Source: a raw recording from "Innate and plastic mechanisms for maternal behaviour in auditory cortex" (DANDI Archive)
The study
Isolated mouse pups emit ultrasonic distress calls, and virgin females can come to retrieve them while co-housed with a mother and litter. The authors imaged calcium in excitatory or inhibitory neurons of the auditory cortex of female mice during tones, pup calls and altered calls, at several stages of co-housing.

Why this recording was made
It is one of many, collected to compare cortical responses across sounds, animals and stages; it was not picked for what it shows and may be uneventful. This C57BL/6 virgin was co-housed and imaged 48 h before she first retrieved pups. Pitch-shifted versions of one call were played (the session name suggests call p26, shifted by 3, 12 and 6 semitones); sound times are not stored. In vivo two-photon imaging of excitatory neurons: a cell brightens as calcium rises with firing. The indicator is not named. One grey panel, 59.14 s, 232 frames at about 3.9 per second, an excerpt (raw frames 773-1006 of 1220). Running mean of 3 frames (0.8 s), light smoothing, fixed contrast, gamma 0.7; brief events are blurred. Motion and bleaching are not corrected. Scale not recorded; orientation may be rotated or mirrored.

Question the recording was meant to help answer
Which auditory cortex neurons, if any, change their activity while pitch-shifted pup calls are played at this stage of co-housing?

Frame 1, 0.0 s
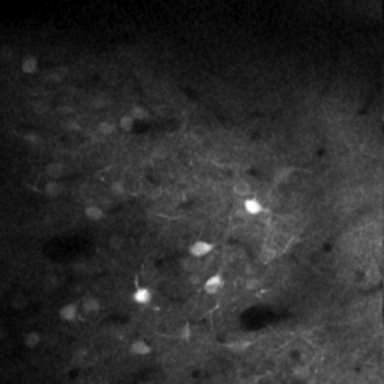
These are excitatory neurons in the auditory cortex of a living virgin mouse, cells that receive sound-driven input from the thalamus and from cortical neighbours and pass it on through local and long-range axons. When such a neuron fires, voltage-gated channels admit calcium, the indicator binds it and the soma brightens; pumps and exchangers then clear the calcium, so the signal usually outlasts the spikes by a second or so. The experiment asks which of these cells respond when a pup call is shifted in pitch, two days before this female first retrieves pups.

At the outset a few somata dominate a sparse population: four are very bright, some with a proximal dendrite visible, while many others are faint. One faint cell beside the brightest is a ring, its cytoplasm labelled and its nucleus dark, as expected of a healthy neuron with indicator kept out of the nucleus. The brightest cells look filled, which could mean high calcium, but also heavy expression or indicator in the nucleus; one frame cannot separate these. Fine dendrites and axons thread the diffuse neuropil glow, and the dark ovals and streaks are probably blood vessels, which carry no indicator. No response can be judged yet; this is the reference for later change.

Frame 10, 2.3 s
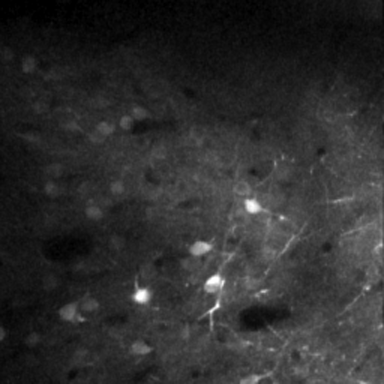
One of the four bright neurons, the lowest central soma, has probably just fired a burst. Its soma brightens by about 40% between 0 and 0.8 s and then holds, while a long process above it, probably its apical dendrite, lights along its length by 0.5 s and has mostly faded by 2 s. Soma and dendrite rising together fit spikes spreading into the dendrite. Thin dendrites usually clear calcium faster than the soma, in cortical pyramidal cells for example (PMC6974354).

A forked process beside that soma rises more slowly, to more than double by 2 s, while the soma is already level. It may therefore belong to another neuron. A further neuron at the lower edge of the field brightens with its thick dendrite between 1.0 and 1.8 s, more than doubling, and begins to fade.

The brightest neuron dims steadily, as if clearing calcium from earlier firing, so its brightness at the start was partly activity. The vessels and the ring cell keep their shape, so these are mainly calcium signals in a nearly fixed plane.

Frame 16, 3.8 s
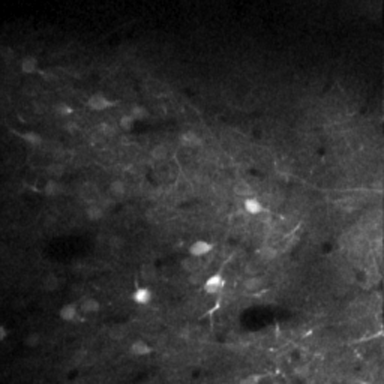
Activity has moved to the opposite part of the population, where several neurons probably begin firing. The pear-shaped neuron above the small elongated vessel, a pyramidal-looking soma with a tapering process, starts to rise near 2.8 s and has doubled by 3.8 s. A bright spot beside it triples between 2.8 and 3.6 s, a tapering soma at the left edge rises from 3.1 s, and fine branched neurites and a long thin fibre light through the central neuropil. Such near-synchronous onsets suggest shared input, though sound, arousal or spontaneous network activity could each supply it.

The neurons that were active first are clearing. The lowest central soma declines slowly, its apical dendrite is already dim, and the forked process beside it has started to fade.

Resting somata and the vessels look the same throughout, so the new structures are better explained by calcium entering processes already in the plane than by a new depth coming into focus. No sound times are available to link the group to a call.

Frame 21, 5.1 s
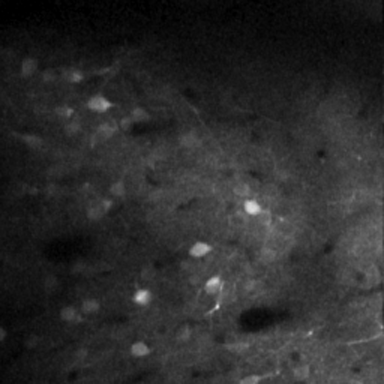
The pear-shaped neuron has probably kept firing, and it reaches about three times its resting level by 4.9 s. A long oblique fibre above the brightest neuron lights briefly, peaking near 4.4 s and back to rest by about 5.1 s. Its whole visible length comes and goes in place, as expected of a dendrite or axon carrying a short calcium signal.

A real, brief movement of the tissue falls at the end of the interval. From about 4.6 s the lowest central soma and the bright soma to its left lose roughly a third of their signal within half a second. Several unrelated cells dip while one brightens, and the whole field slides by about one pixel. The other somata's calcium falls much more gradually, so this abrupt drop is mainly a slightly different slice through the two cells. The pear-shaped neuron was rising before the movement began, so its response does not depend on it.

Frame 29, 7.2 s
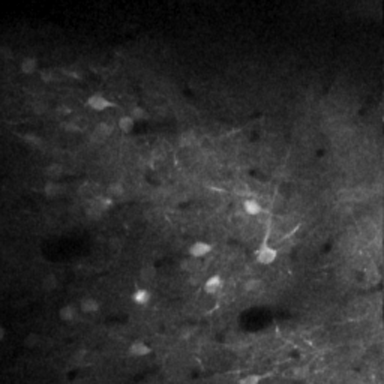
A pyramidal-looking neuron below and beside the brightest cell has probably fired a burst. A faint soma already lay at that spot; it starts to rise near 6.4 s and about doubles by 7.2 s. The thick apical-like dendrite and an oblique process brighten with it, as expected if spikes invade the dendrites. Its darker centre fits indicator confined to the cytoplasm.

The brief tissue movement is over by about 6 s, and the vessels and resting somata have returned to their earlier appearance, so refocusing does not explain this rise. By 7.2 s short neurites near the brightest neuron and in the lower neuropil brighten too, as does the rounded soma at the end of the small elongated vessel. Several cells are therefore becoming active within about a second, which suggests common input of unknown origin.

The long oblique fibre stays dim after its brief signal, and the pear-shaped neuron holds a partly raised level.

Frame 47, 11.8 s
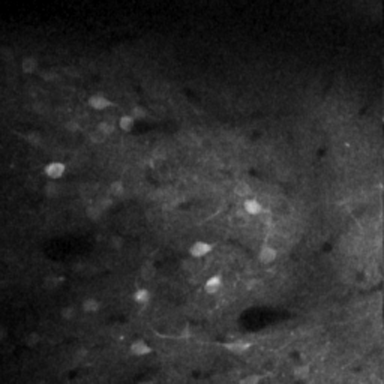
Several neurons have probably fired in turn. Just after 7.2 s the rounded soma at the end of the small elongated vessel doubles, peaking near 8 s and then decaying over several seconds. Branched neurites spread through the central neuropil with it and fade by about 9.5 s, and the diffuse neuropil brightens by roughly a tenth. That points to many dendrites and axons active together, as neuropil calcium usually pools many neurons' processes (PMC5519560). The lowest central soma then rises again, by about 40%, from 7.9 to 9.0 s.

A neuron at the left edge of the labelled population gives the clearest somatic response so far. At rest until 10 s, it increases more than fourfold by about 11.3 s as a bright ring with a dark nucleus. A spindle-shaped soma below the large vessel rises by more than half between 10.8 and 11.5 s, along with a long thin process.

The pyramidal-looking neuron dims in place, consistent with calcium clearance. Nearby resting cells and the vessels hold steady. Without sound times, none of these events can be tied to a call.

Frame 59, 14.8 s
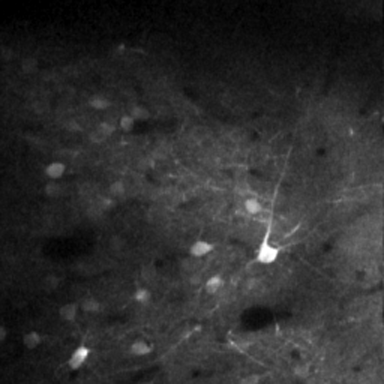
The pyramidal-looking neuron has probably fired two further bursts, each adding calcium before the last was cleared. Its soma doubles between 12.3 and 13.3 s, sags until about 14.1 s, then climbs steeply towards the display limit by 14.8 s as the full apical-like trunk, oblique and basal processes light with it.

A second neuron, at the lower left, has also fired: level until 13.1 s, it rises smoothly to about six times its resting signal by 14.8 s. The lower-edge neuron with the thick dendrite adds a smaller transient near 12.5 s. At about 14.6 s many neurites across the field brighten within a few frames and the diffuse neuropil rises as well, so the second burst belongs to a widespread event that probably reflects shared excitatory drive.

The left-edge neuron fades in place as it clears calcium. The vessels and resting cells keep their shape through the surge, which argues against a change of focus. Repeated firing alone is not evidence of a call response, because the sound times are unknown.

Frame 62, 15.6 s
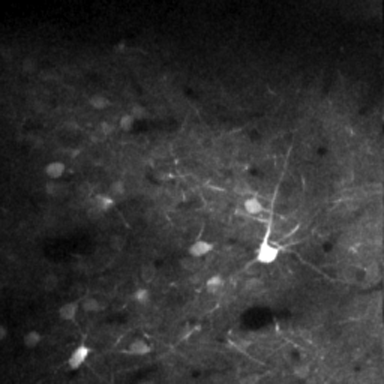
The widespread event is still recruiting neurons. The pyramidal-looking neuron holds its soma at the top of the display range, so further firing there could be hidden, while its oblique and lower-right processes become clearer. They radiate from its soma, and they probably carry calcium that entered with the spikes.

A wedge-shaped cell left of centre more than doubles between 14.8 and 15.6 s, with a thin process beyond it. The lower-left neuron gains a little more, and a multipolar cell close to it begins a slow rise. Crisp fibres across the central neuropil brighten by 15.4 s and hold, as expected of axons and dendrites active together. The diffuse neuropil glow is rising as well.

The bright soma above the pyramidal-looking neuron has only just begun to climb at 15.6 s, so the cells are joining over about a second rather than in one step. The landmarks keep their place and shape, so refocusing is not needed to explain the new neurites.

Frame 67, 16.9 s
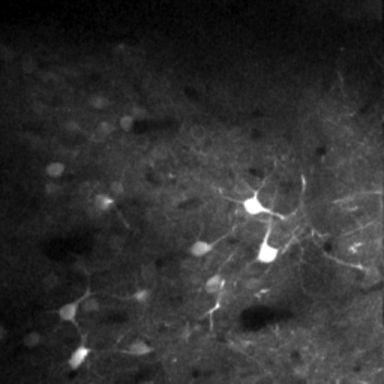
The bright neuron just above the pyramidal-looking cell has probably fired a strong burst. Its soma climbs from 15.4 s to the display limit by about 16.4 s, and its side and upper dendrites brighten until 16.9 s, as expected if spikes invade them. The bright soma to its lower left changes little.

Other processes join it. The forked process beside the lowest central soma nearly triples while that soma stays level, so the fork probably belongs to a different neuron. A branched neurite also lights in the neuropil to the right. At the lower left the multipolar cell nearly doubles as its branching processes appear, which makes it a further active cell.

The pyramidal-looking neuron keeps its soma at the limit while the far part of its apical-like dendrite and its lower-right process fade. Faster calcium clearance in thin dendrites than in the soma would do this, although a small change of focus could add to it. The two central neurons overlap, but their last onsets are more than a second apart, so shared input is possible rather than shown.

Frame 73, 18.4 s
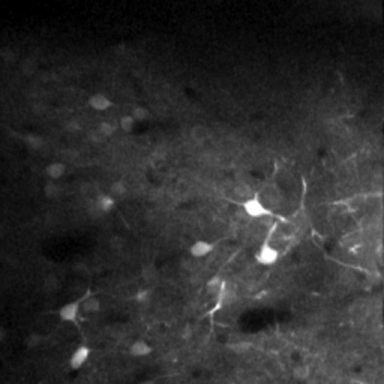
The two central active neurons keep their calcium high, or continue firing, while the tissue makes a brief movement. From about 17.7 to 18.4 s the field slips by around half a pixel, the pyramidal-looking soma gains a dimmer lower-left edge and its upper neighbour looks broader. Those outline changes point to a slightly different slice through both cells, so they should not be read as calcium.

The pyramidal-looking neuron's apical trunk is no longer visible beyond its first part. Clearance in the dendrite and the change of slice may both contribute. The forked process beside the lowest central soma stays near its maximum and the multipolar cell at the lower left continues to rise slowly, whereas the lower-left neuron next to it starts to lose calcium.

Above the small elongated vessel, the pear-shaped neuron strengthens by about half from 17.9 s. It overlaps the movement, so this is probably a modest transient but not a secure one.

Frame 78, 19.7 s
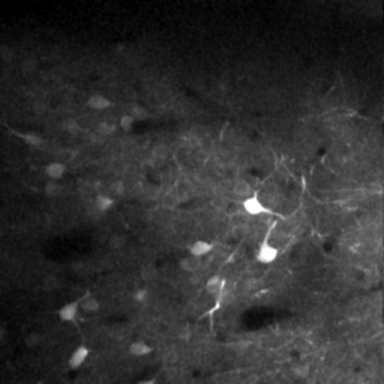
The two central neurons keep their calcium high, and other cells join a new bout of activity. The pyramidal-looking neuron has stayed near the display limit for about five seconds, although its earlier signal faded over about four. That suggests continued spiking, but the ceiling could hide a slow decline.

The left-edge neuron has probably fired again: its fading signal turns upward near 18.7 s and gains about 40% by 19.7 s. A tapering soma further out at the left edge also brightens, from about 18.7 s. At 19.5 to 19.7 s fine branched neurites spread through the central and upper neuropil and the diffuse glow rises with them, so axons and dendrites of many cells are probably active together.

The brief movement has ended and the tissue has settled back near its earlier position. The long fibre running from the central neurons into the deeper-glowing neuropil fades without any matching change in the landmarks, as expected if it is clearing calcium. The ring cell beside the upper neuron keeps a dark nucleus and an almost constant signal.

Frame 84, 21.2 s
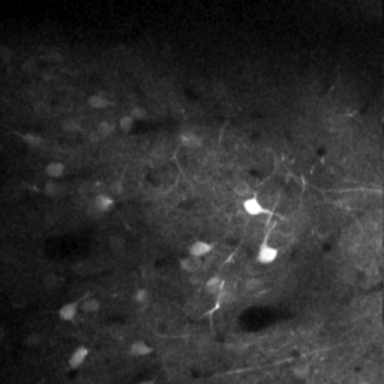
A small ring-shaped neuron touching the underside of the left bright soma has probably fired a brief burst. Its signal climbs by about 70% from 19.5 to 20.2 s and falls most of the way back by 21.2 s, with its nucleus dark throughout. The wedge-shaped cell left of centre also rises again by about a quarter, and the left-edge neuron peaks and resumes clearing.

A straight dendrite appears beside the pyramidal-looking neuron's short upper process, clear from 20.5 s and crossing the side dendrite of the upper neighbour. It follows the line of the apical trunk seen during the earlier burst, so it is probably that trunk again. It could have refilled with calcium from back-propagating spikes, or have returned to the slice after the recent movement.

By 21.2 s the pyramidal-looking soma drops just below the display limit and shows faint internal shading, which is probably the start of calcium clearance after its long plateau. The upper neighbour remains at the limit. Fine neurites beyond it fade after their shared peak near 20 s.

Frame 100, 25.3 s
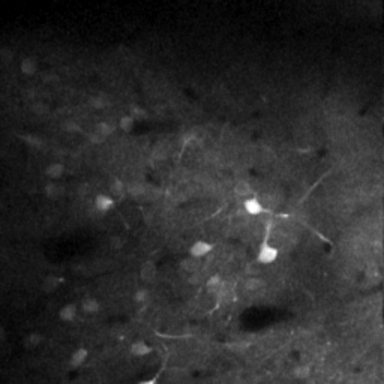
The pyramidal-looking neuron has probably ended its long plateau, cleared part of its calcium, then fired again. Its soma falls by about 30% from 21.2 to 23.6 s as its apical-like dendrite fades, then recovers about a quarter by 25.1 s, with soma and dendrite rising together. The upper neighbour declines only slightly and stays close to the display limit.

A round soma at the upper left has probably fired as well: it nearly triples between 22.0 and 23.0 s and then decays in place, leaving a clear ring. The wedge-shaped cell rises again by 22.3 s and stays high. The lower-left neuron, its multipolar neighbour and the left-edge neuron all lose signal steadily, the smooth decline expected of calcium clearance.

Near 24.6 to 25.3 s several processes light together with the pyramidal-looking neuron's rebound: a bright segment beyond the upper neighbour's side dendrite, two straight processes towards a small vessel, and a curved fibre lower down. They are probably dendrites or axons of other neurons joining the same bout. The landmarks do not change.

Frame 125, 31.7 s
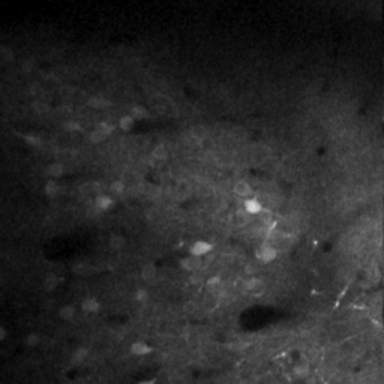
The pyramidal-looking neuron is clearing its calcium after the long active period. Its soma falls smoothly, with a time constant of about 4 s, and is a faint body by 31.7 s. Its upper neighbour dims as well, by about a third. Returning towards the earlier faint state supports activity, rather than heavy expression, as the cause of the plateau.

Meanwhile other cells fire. Between these two neurons a blurred soma with two opposed processes has probably fired a burst: its processes rise first and nearly triple from 26.1 to 27.1 s, the soma peaks near 28 s, and both then fade. The small ring-shaped neuron below the left bright soma fires again, gaining about 45% from 29.4 to 30.5 s. A soma at the lower left margin rises near 26 s, and beaded processes in the deeper-glowing neuropil brighten to 31.7 s, probably active axons or dendrites.

The lower-left neuron reaches its resting level and the wedge-shaped cell declines. The left bright soma changes little and the vessels keep their shape, so drift is not needed to explain the fading.

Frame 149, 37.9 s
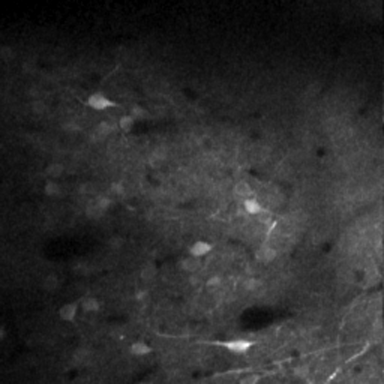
Three neurons have probably fired, while the pyramidal-looking neuron's soma stays quiet. The spindle-shaped cell below the large vessel, which gave a weaker transient near 11.5 s, starts to rise at 34.6 s and nearly quadruples by 36.1 s. Its opposed processes light with the soma, as expected of a burst invading the dendrites, and it then begins to clear. At the same onset, 34.6 s, the lower-edge neuron doubles and its thick dendrite lights, and long fibres in the lower neuropil brighten. Near-synchronous onset suggests common input.

The pear-shaped neuron gives two transients. A small one peaks at about 33.3 s and partly decays, and a larger one rises from 35.8 s to more than double by 37.4 s, with processes visible at both ends.

A short process above the pyramidal-looking soma flares at about 32.3 s and again near 36.5 s while that soma keeps fading. It is probably another neuron's dendrite, or a local dendritic signal. A brief movement near 33 s disturbs only a few frames. None of these events can be tied to a call.

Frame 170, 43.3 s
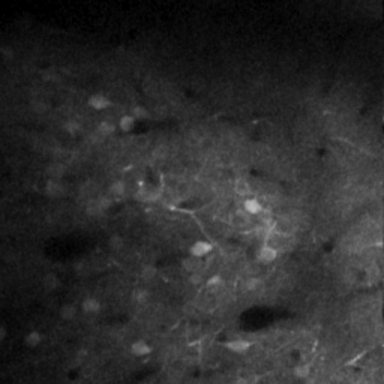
Activity passes to another group as the last one clears. The spindle-shaped cell below the large vessel falls to about half and the pear-shaped neuron fades more slowly, both in place. At about 38 s the rounded soma at the end of the small elongated vessel rises by more than two thirds, peaking near 38.7 s, as fine neurites spread through the central and upper neuropil and the diffuse glow brightens. Many processes active at once point to shared drive.

The small soma below the left bright one gives a modest transient, gaining about 40% from 39.7 to 40.7 s. It lies where one of the four initially bright neurons was, so that neuron has dimmed but still fires.

The pyramidal-looking neuron then fires again: at rest until 41.2 s, its soma gains about 60% by 42.0 s with its apical-like dendrite, and it weakens by 43.3 s. A branched neurite reaching towards the left bright soma, fibres around a small vessel and a soma at the lower left margin brighten during the same seconds. None of these can be tied to a call.

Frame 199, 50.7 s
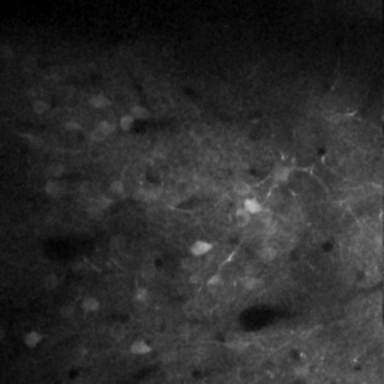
Several neurons fire in turn while the pyramidal-looking neuron clears its calcium, its soma and apical-like dendrite fading towards rest. A soma at the lower left margin rises in two steps and has doubled by 45.8 s. The pyramidal-looking cell's upper neighbour then fires a brief burst, gaining about 25% from 45.6 to 46.8 s and decaying within two seconds.

A small ring-shaped cell touching that neighbour's lower left has probably fired too: its signal climbs by about two thirds from 48.6 to 49.7 s, with a dark nucleus, and then declines. From 49.2 s a faint soma near the small vessel gains about 60% by 50.7 s as dendrites radiating from it become bright. Soma and branches rising together fit a burst, with thin dendrites showing a strong signal beside a soma that is probably deeper or partly out of focus.

A forked neurite in the deeper-glowing neuropil peaks around 47 to 48 s and fades. The vessels and resting somata stay unchanged, which supports calcium rather than a moving plane. No response can be tied to a call.

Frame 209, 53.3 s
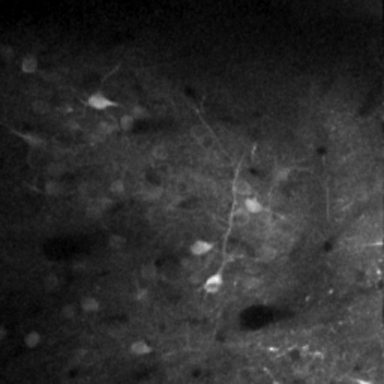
A pyramidal neuron just below the left bright soma has probably fired a burst, among the most convincing of the recording. At rest until 52.2 s, its soma more than doubles by 53.3 s and a long apical dendrite lights with it, as expected if spikes spread into the dendrite. The nucleus stays dark. It occupies the place of one of the four initially bright neurons, the lowest central one, and the dendrite follows the path that lit in the first second, so this is the same neuron firing again after a long decline.

The pear-shaped neuron fires first: it triples between 50.7 and 52.7 s as its processes light. The round soma at the upper left joins it, also tripling from 51.5 to 52.5 s. Beaded neurites in the deeper-glowing neuropil brighten around 52 s, probably active axons or dendrites.

The radiating cell near the small vessel keeps most of its signal. The left bright soma, the vessels and the resting cells barely change, so these are calcium rises in a steady plane. None can be tied to a call.

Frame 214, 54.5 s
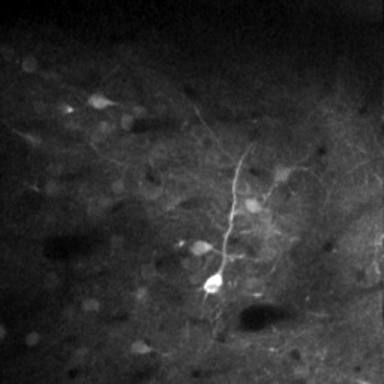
The pyramidal neuron below the left bright soma has probably kept firing, adding calcium faster than it is cleared. Its soma climbs by another half from 53.3 to 54.5 s, with its core reaching the display limit, while its apical dendrite strengthens and a short basal process becomes distinct. A rise lasting about two seconds since 52.3 s fits a train of spikes better than a single one. The dark nucleus shrinks to a narrow slit, probably because glare from the saturated cytoplasm hides it.

The pear-shaped neuron fades gradually, consistent with clearance after its burst, and the beaded neurites in the deeper neuropil die away.

The radiating cell near the small vessel gains about a quarter in its soma as some of its dendrites brighten again, so it has probably fired once more. Fine central fibres emerge by 54.5 s, and small bright spots beside the left bright soma and near the pear-shaped neuron brighten from about 54.0 s, probably active processes. The vessels keep their shape. None of these events can be tied to a call.

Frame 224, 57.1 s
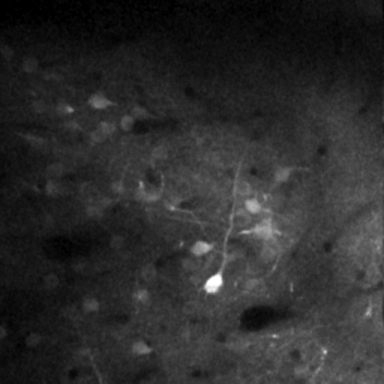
The pyramidal neuron below the left bright soma keeps high somatic calcium while its dendrite clears. The soma stays near the display limit and the last trace of its dark nucleus is lost, probably to glare. The apical dendrite peaks at about 54.8 s and loses nearly all of its extra signal by 57.1 s, its far end included. Calcium signals are typically faster in dendrites than in somata (PMC6974354), so firing may be easing, although the saturated soma cannot show it.

To the right of that dendrite, the blurred soma with two opposed processes has probably fired again. It nearly doubles between 53.8 and 56.3 s and then begins to fade. The same cell lit in the same shape near 27 s, which favours activity over a chance change of focus.

The pear-shaped neuron continues to clear, losing more than a third of its signal. The radiating cell also dims, and a curved fibre and a thin process above the large vessel brighten until about 56.3 s and fade, as expected of brief signals in active processes.

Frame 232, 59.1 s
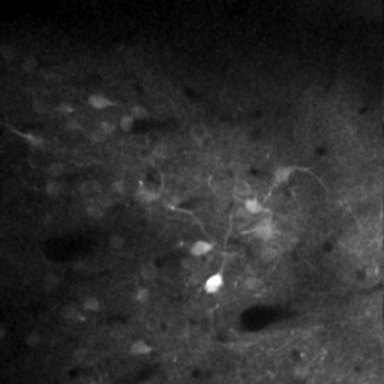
The pyramidal neuron below the left bright soma still holds high somatic calcium, while its apical dendrite has nearly finished clearing and stays faint. The soma declines only slightly, and at the display limit a slow fall or continued spiking would be hidden. A thin process that appears beneath it from about 58.1 s does not follow its soma or apical dendrite. It lies on the path of the forked process seen earlier, and so probably belongs to another neuron.

The radiating cell near the small vessel has probably fired again: its soma gains about a third from 57.3 to 58.4 s, while a long curved dendrite and a beaded one regain their signal. The pear-shaped neuron adds a small transient, up by about a quarter at 57.9 s, and central fibres and the diffuse glow brighten around 58 s.

At the left edge, a soma and its tapering process nearly double from 57.9 to 59.1 s, so it is probably still active at the end. The landmarks stay in place. The excerpt ends with many cells active at different times, none assignable to a call without sound times.

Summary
Excitatory neurons in auditory cortex take up calcium when they spike, and the indicator brightens until pumps and exchangers clear it. Here many neurons and their dendrites lit up in place, usually rising within one to two seconds and fading over one to six. Vessels and resting somata kept their position to within about a pixel, so most appearing neurites are probably active processes. Brief movements near 5 and 18 s, and weaker ones near 28 and 33 s, disturbed only a few frames.

Three of the four initially bright somata later dimmed, so their brightness partly reflected calcium. The left-edge neuron fired at 10-11.5 s and the lower-left neuron at 13-15 s. The pyramidal-looking neuron fired near 7 s, again from 12.3 s to a plateau lasting to about 21 s, cleared after a rebound at 25 s, and fired at 42 s. Its upper neighbour joined from 15.4 s. The cell below the large vessel fired at 34.6 s, and the pear-shaped neuron repeatedly, most strongly at 51-53 s. The lowest central neuron fired at 0.5, 8, 40 and 52 s, with the same apical dendrite lit at the first and last.

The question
This movie identifies neurons that change, but not which respond to calls. The strongest candidates, each rising from a steady baseline and decaying, are the pyramidal-looking, left-edge, lower-left and lowest central neurons, the cell below the large vessel, the pear-shaped neuron and the soma beside the small elongated vessel. Groups joined near 7, 14.6, 34.6, 38 and 52 s. Auditory cortex is also active without sound (PMC6968873), so without sound times or a silent baseline spontaneous firing explains everything equally well. Pitch tuning and any effect of co-housing cannot be judged from one female at one stage. Earlier work found that auditory cortex responses to pup calls grow during co-housing up to retrieval (PMC8387235), but this clip cannot test that.

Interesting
1. The diffuse neuropil brightened in waves, often about 3.8 s apart, and many soma and neurite onsets fell on their rising edges. The rhythm could follow repeated sounds, an arousal or breathing cycle, or spontaneous population events. It is only marginally better than chance in 59 s, so my confidence is low. Test: align the full recording to sound times, with breathing, pupil and locomotion.

2. The pyramidal-looking neuron held high calcium from about 15 to 21 s, overlapping with its upper neighbour. This could mean sustained firing from shared input. I am fairly sure of the activity, but not of its cause, and saturation hides its shape. Test: unclipped traces, then paired recordings.

3. The left bright soma looks filled and stayed within about a quarter of its median level. It may be quiet, or carry indicator in its nucleus; nucleus-filled neurons responded less in another cortical study (PMC9699699). I am moderately sure it is steady, but unsure why. Test: nuclear staining and evoked spiking.

4. The forked process beside the lowest central soma was strongly active at 1-4 s and 16-22 s but stayed dark during that soma's large burst at 52-56 s. It is therefore probably another neuron's dendrite; I am fairly confident. Test: trace its parent in a stack.

